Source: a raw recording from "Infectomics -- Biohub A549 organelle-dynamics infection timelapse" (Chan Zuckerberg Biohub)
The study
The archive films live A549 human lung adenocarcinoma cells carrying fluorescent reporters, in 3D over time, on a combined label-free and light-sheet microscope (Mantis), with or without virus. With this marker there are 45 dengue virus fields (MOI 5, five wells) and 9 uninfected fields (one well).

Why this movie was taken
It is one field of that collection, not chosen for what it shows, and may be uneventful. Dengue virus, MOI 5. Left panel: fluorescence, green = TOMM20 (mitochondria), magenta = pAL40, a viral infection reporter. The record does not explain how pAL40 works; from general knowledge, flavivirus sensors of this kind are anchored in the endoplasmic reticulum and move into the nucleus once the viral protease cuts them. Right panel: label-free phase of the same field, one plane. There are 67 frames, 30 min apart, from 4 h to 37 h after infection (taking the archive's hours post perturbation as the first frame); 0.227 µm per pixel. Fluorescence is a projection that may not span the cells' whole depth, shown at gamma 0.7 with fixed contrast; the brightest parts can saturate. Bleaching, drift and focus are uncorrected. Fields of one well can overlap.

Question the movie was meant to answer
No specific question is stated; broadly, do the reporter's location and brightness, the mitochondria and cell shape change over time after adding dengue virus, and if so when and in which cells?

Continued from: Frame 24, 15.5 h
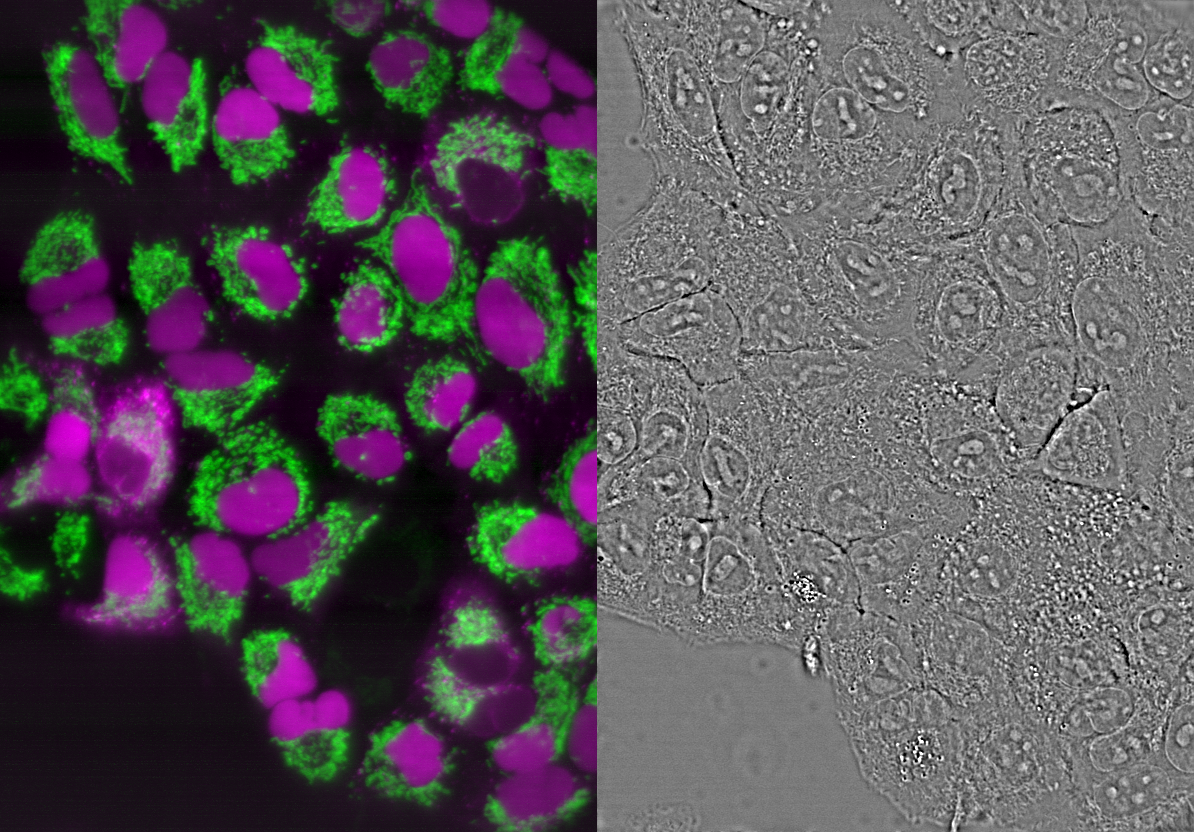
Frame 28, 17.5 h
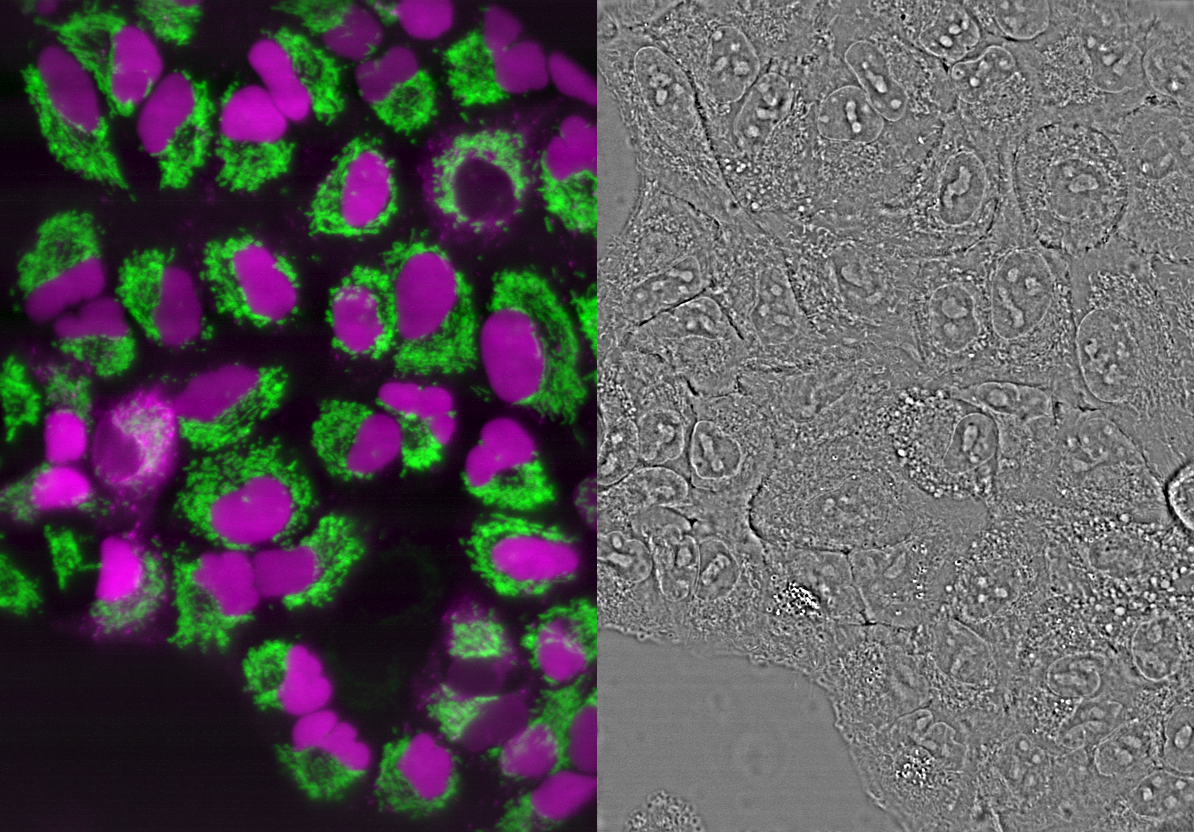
The cells that divided around 15.5 h are rebuilding as interphase cells, and their nuclei change shape without losing reporter. The central daughters' oval nuclei become lobed by 16 h and curve round a mitochondria-rich area with a hollow core. That core is probably the centrosome–Golgi region, though in Zika-infected cells replication membranes also gather beside the nucleus (PMC10754076). Forces from microtubules on soft early-G1 nuclei, or chromosome missegregation, could explain the lobing; it need not be viral. A cell at the right edge, nucleus-positive until about 16 h, has rounded by 17.5 h with dim, diffuse pAL40, fitting another envelope-breakdown reset.

Cleavage still looks uneven. A third small reporter-rich left cell fills its nucleus between 15.5 and 17.5 h as its cytoplasmic pAL40 thins, like the two before it, but their larger neighbour's nucleus remains about half as bright as its cytoplasm. The upper-right holdout also keeps a dark nucleus, while its mitochondria spread from a one-sided cap into a ring.

A central cell gathers prominent refractile granules, perhaps lipid droplets or vacuoles, yet keeps its mitochondrial network. No cell is visibly dying, so filled nuclei and healthy-looking mitochondria coexist.

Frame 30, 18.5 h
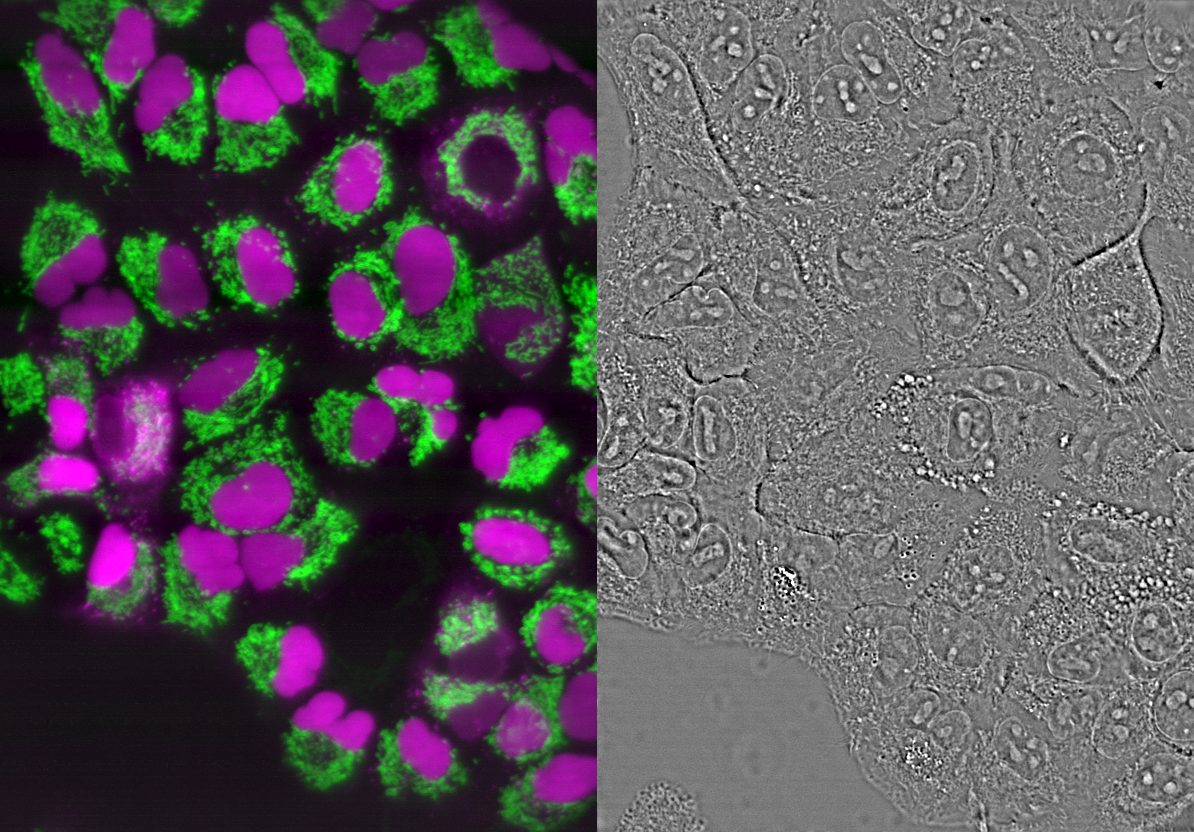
A large nucleus-positive cell on the right enters mitosis and shows the reset as it starts. Its nucleus is still oval and filled with pAL40 at 18 h. By 18.5 h the cell has contracted into a teardrop on fine retraction fibres, the smooth nuclear outline is gone in phase, and the reporter is dim and spread through the cell. Its dense mitochondrial mass has loosened into separate short tubules across the cytoplasm. Envelope breakdown, probably at prometaphase, fits all of this better than reversed cleavage or cell death, so this fall in nuclear pAL40 does not mean infection has cleared.

At the right edge, the place of the rounded cell holds a bright, filled nucleus by 18 h, probably a daughter that has re-imported reporter.

The upper-right holdout's mitochondria close into a tighter ring around a nucleus that stays dark, and the large reporter-rich left cell still keeps most pAL40 in its cytoplasm. Interphase mitochondria elsewhere are unchanged.

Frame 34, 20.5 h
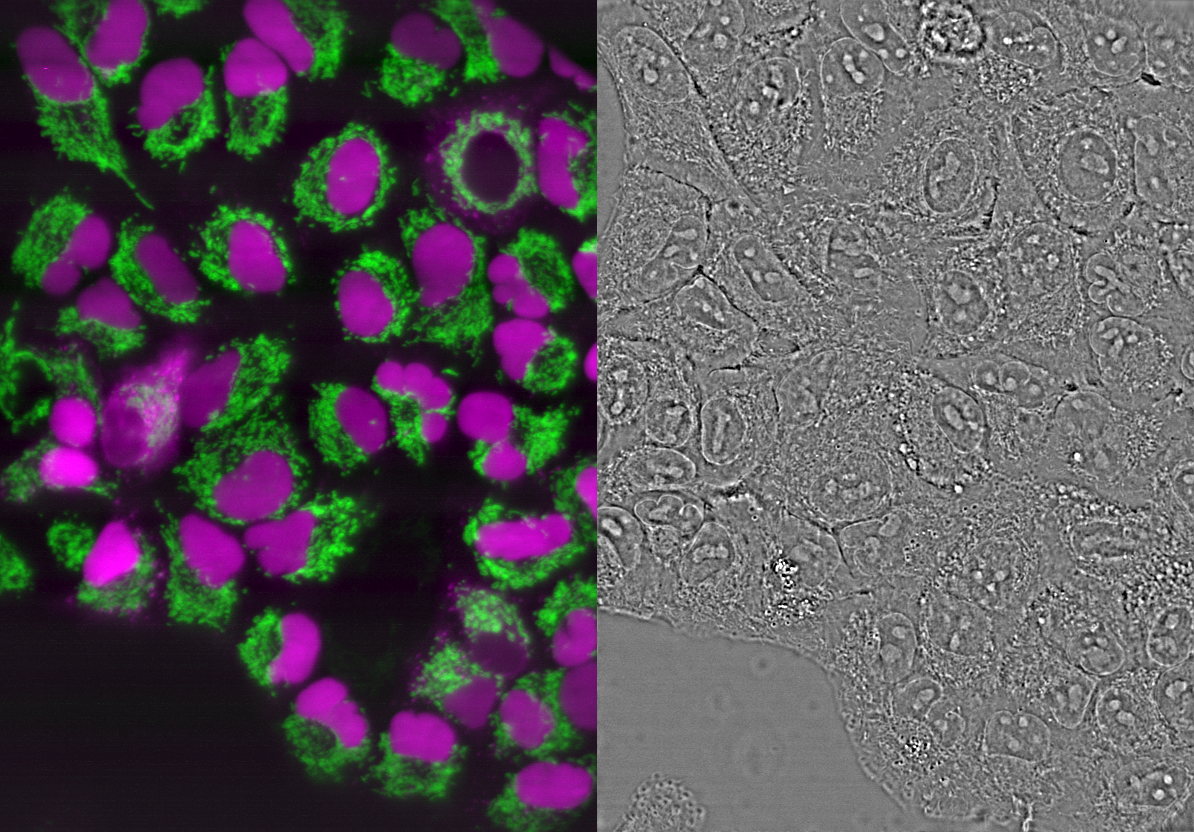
The teardrop cell completes mitosis, and its daughters show how lobed nuclei form here. By 19 h it is two small cells whose compact nuclei already hold pAL40, fitting another rapid re-import. By 19.5 h the mitochondria gather on one side and the nuclei indent toward them; by 20.5 h both are lobed around a mitochondria-rich area. Because lobing deepens after the nuclei re-form, inward pushing or pulling near the centrosome is more likely than missegregation alone.

The earlier central daughters remain lobed five hours after division, one narrowing to a near-dumbbell, and a lower-edge nucleus becomes lobed without dividing in this interval. A brief early-G1 state is therefore not enough; a viral contribution is possible but unproven.

Reporter release reaches a laggard: in the dim lower-right pair, one nucleus brightens without division, from about 0.16 at 17.5 h to 0.29 at 20.5 h on a relative scale, passing its own cytoplasm, while its neighbour stays dim. The upper-right holdout keeps a dark nucleus, and the large left cell stretches while retaining cytoplasmic pAL40. A rough refractile body appears at the upper edge by 19 h and persists without dividing, perhaps a dying cell. Interphase mitochondria elsewhere remain networked.

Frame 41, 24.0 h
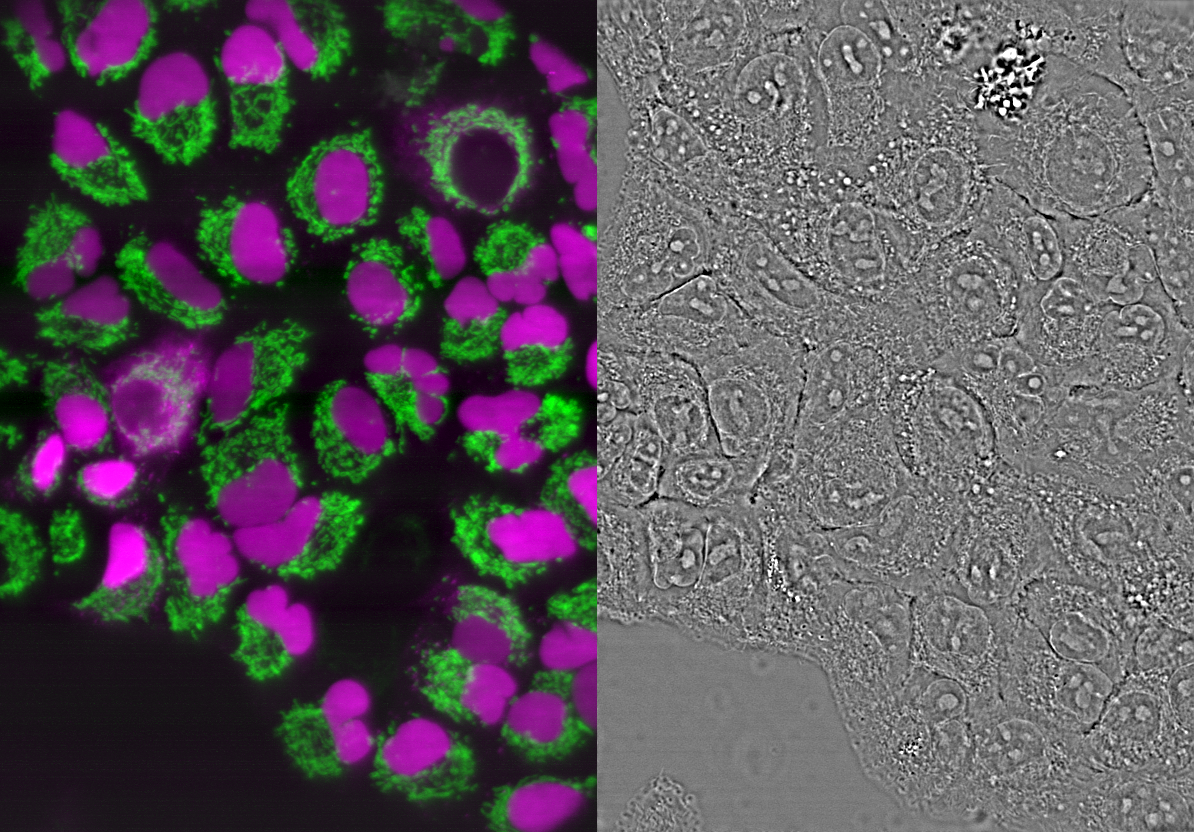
Reporter release is reaching cells that lagged. In the lower-right pair, the nucleus that was already filling at 20.5 h brightens by a further three quarters, and its neighbour, still dim then, follows from about 22 h and has doubled by 24 h. Neither visibly divides, so import after mitosis cannot explain the rise; delayed protease cleavage, offset by a few hours between adjacent cells, fits. The upper-right holdout keeps a dark nucleus, and the large left cell keeps most pAL40 in its cytoplasm.

Three nucleus-positive cells repeat the mitotic reset: one right of centre by 21 h, one at upper left by 22 h and a reporter-rich left cell by 22.5 h. The left cell's pAL40 is dim and dispersed at 22.5–23 h, yet both daughters have brightly filled nuclei at 23.5 h.

Two lower-edge nuclei deepen into dumbbells without dividing, while a neighbouring lobed nucleus becomes oval. Lobing is therefore reversible, favouring shifting forces on the nucleus over missegregation there.

At the upper edge, refractile blebs form from 23.5 h and cluster by 24 h, where mitochondrial signal is faint and a filled nucleus is gone: death or blebbing mitosis, unresolved. Interphase mitochondria elsewhere stay networked.

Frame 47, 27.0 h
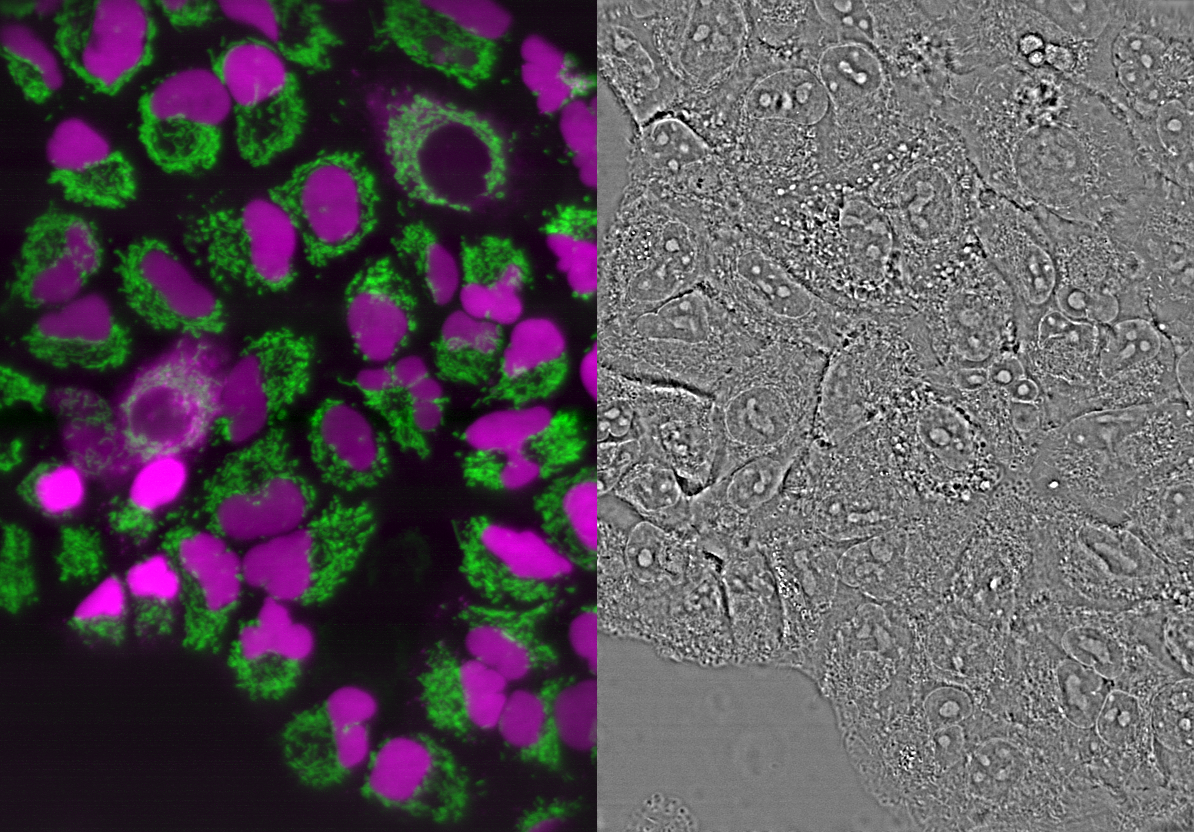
Reporter-positive cells keep cycling. The brightest lower-left cell holds a filled nucleus through 25.5 h, rounds by 26 h with pAL40 and mitochondria dispersed, and by 26.5 h is two daughters with compact, reporter-filled nuclei, which respread by 27 h. A cell beside the large left holdout loses its filled nucleus between 26.5 and 27 h as its mitochondria scatter, fitting another mitotic entry.

Two cells still resist: the upper-right nucleus stays dark and the large left cell retains cytoplasmic pAL40, while the later of the lower-right pair's nuclei brightens further, supporting staggered release.

The upper-edge blebs shrink without yielding daughters, so that cell probably died; its cause is unknown. Several round bodies remain, each lying in a hole in a nucleus-positive neighbour's mitochondrial network and carrying traces of pAL40, so that neighbour has probably engulfed apoptotic fragments. Refractile granules, until now most prominent round one central nucleus, gather around others from about 25 h, perhaps lipid droplets or vacuoles; similar granules ring some uninfected cells, so they need not be viral, and mitochondria stay networked. One central nucleus remains split into rounded lobes with mitochondria in the clefts, so missegregation is plausible for this cell.

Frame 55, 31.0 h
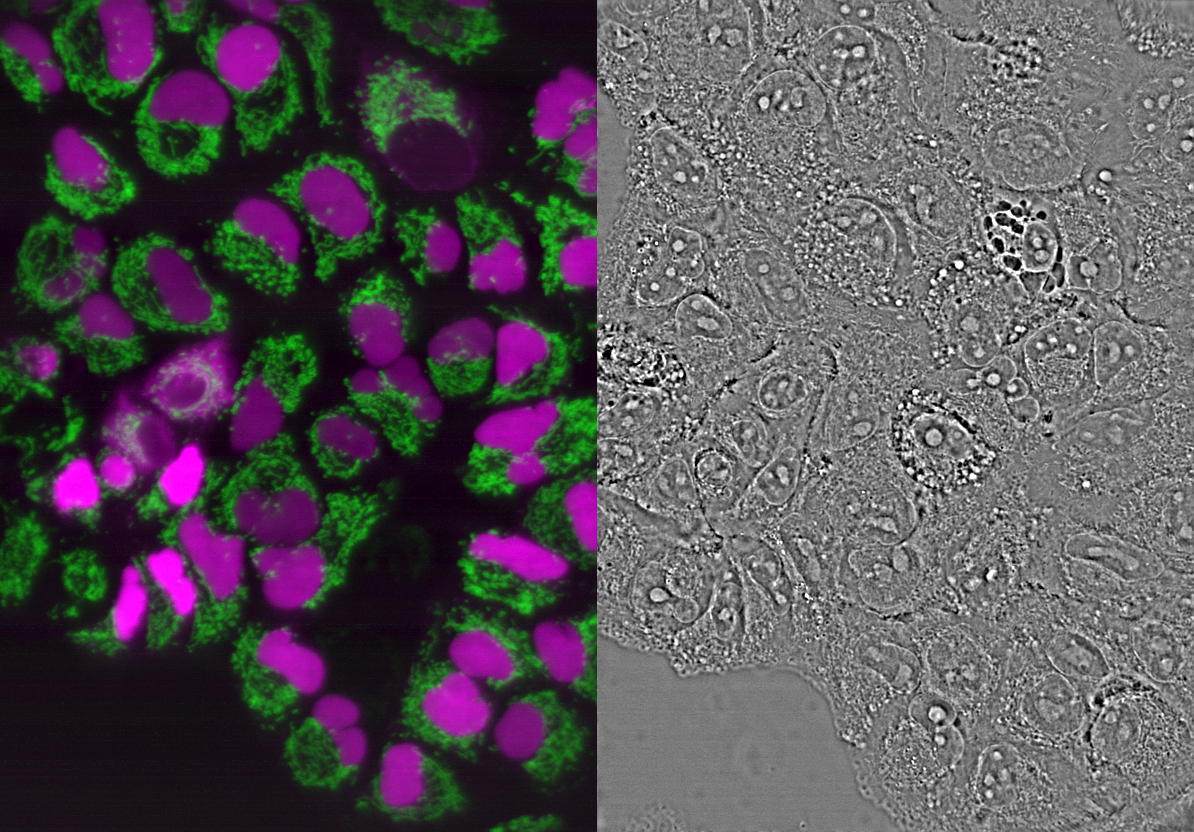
The large left holdout finally divides, providing a useful control. It rounds by 29 h with pAL40 and mitochondria dispersed, splits by 29.5 h, and by 31 h its daughters have respread with interphase nuclei. Yet pAL40 stays mostly cytoplasmic, without the rapid nuclear filling seen after earlier divisions. Mitosis alone therefore does not free this reporter; most probably remains ER-tethered and uncleaved, although slower import cannot be excluded. The upper-right nucleus also stays dark while its mitochondrial ring shifts back to a one-sided cap.

Beside the left pair, the cell that entered mitosis at 27 h gives two rough bodies by 28 h, probably daughters, whose nuclei hold pAL40 again by 29 h; one remains rough at 31 h.

A central granular cell compacts its mitochondria around a smaller nucleus ringed by refractile granules, suggesting stress. Vacuole-like structures also gather in an upper-right neighbour, but similar roughening at the lower edge largely subsides by 31 h, so it need not mean death. A viral cause remains unproven.

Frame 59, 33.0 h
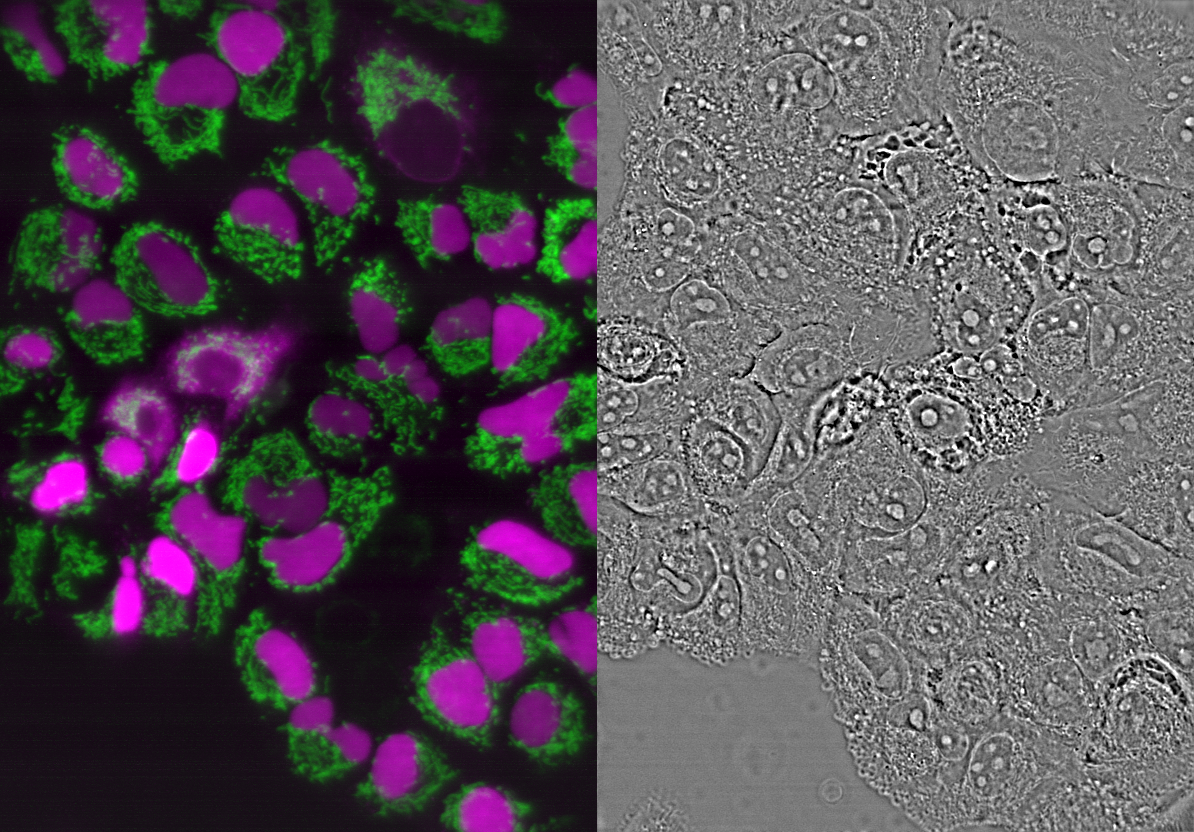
One nucleus-positive cell beside the large left pair now dies, the clearest death so far. At 31 h it is flat, with a pAL40-filled nucleus and networked mitochondria. By 31.5 h it has shrunk into a blebbing body, and by 32.5 h both reporters are nearly gone from a rough remnant that yields no daughters. Contraction and blebbing suggest apoptosis, with reporter probably lost as membranes fail or the body leaves the projected depth. Reporter release preceded death, but most positive neighbours survive, so a viral cause is unproven.

A nearly unlabelled lower cell rounds at 32 h and has respread by 33 h, probably after dividing.

The large left cell's daughters still hold pAL40 mainly in cytoplasm 3.5 h after division, weakening slow import as the explanation. The upper-right nucleus also stays dark.

The central granular cell survives. Beside it, the cell with the split nucleus loosens its mitochondria into sparser tubules by 33 h without rounding, possibly stress or spreading.

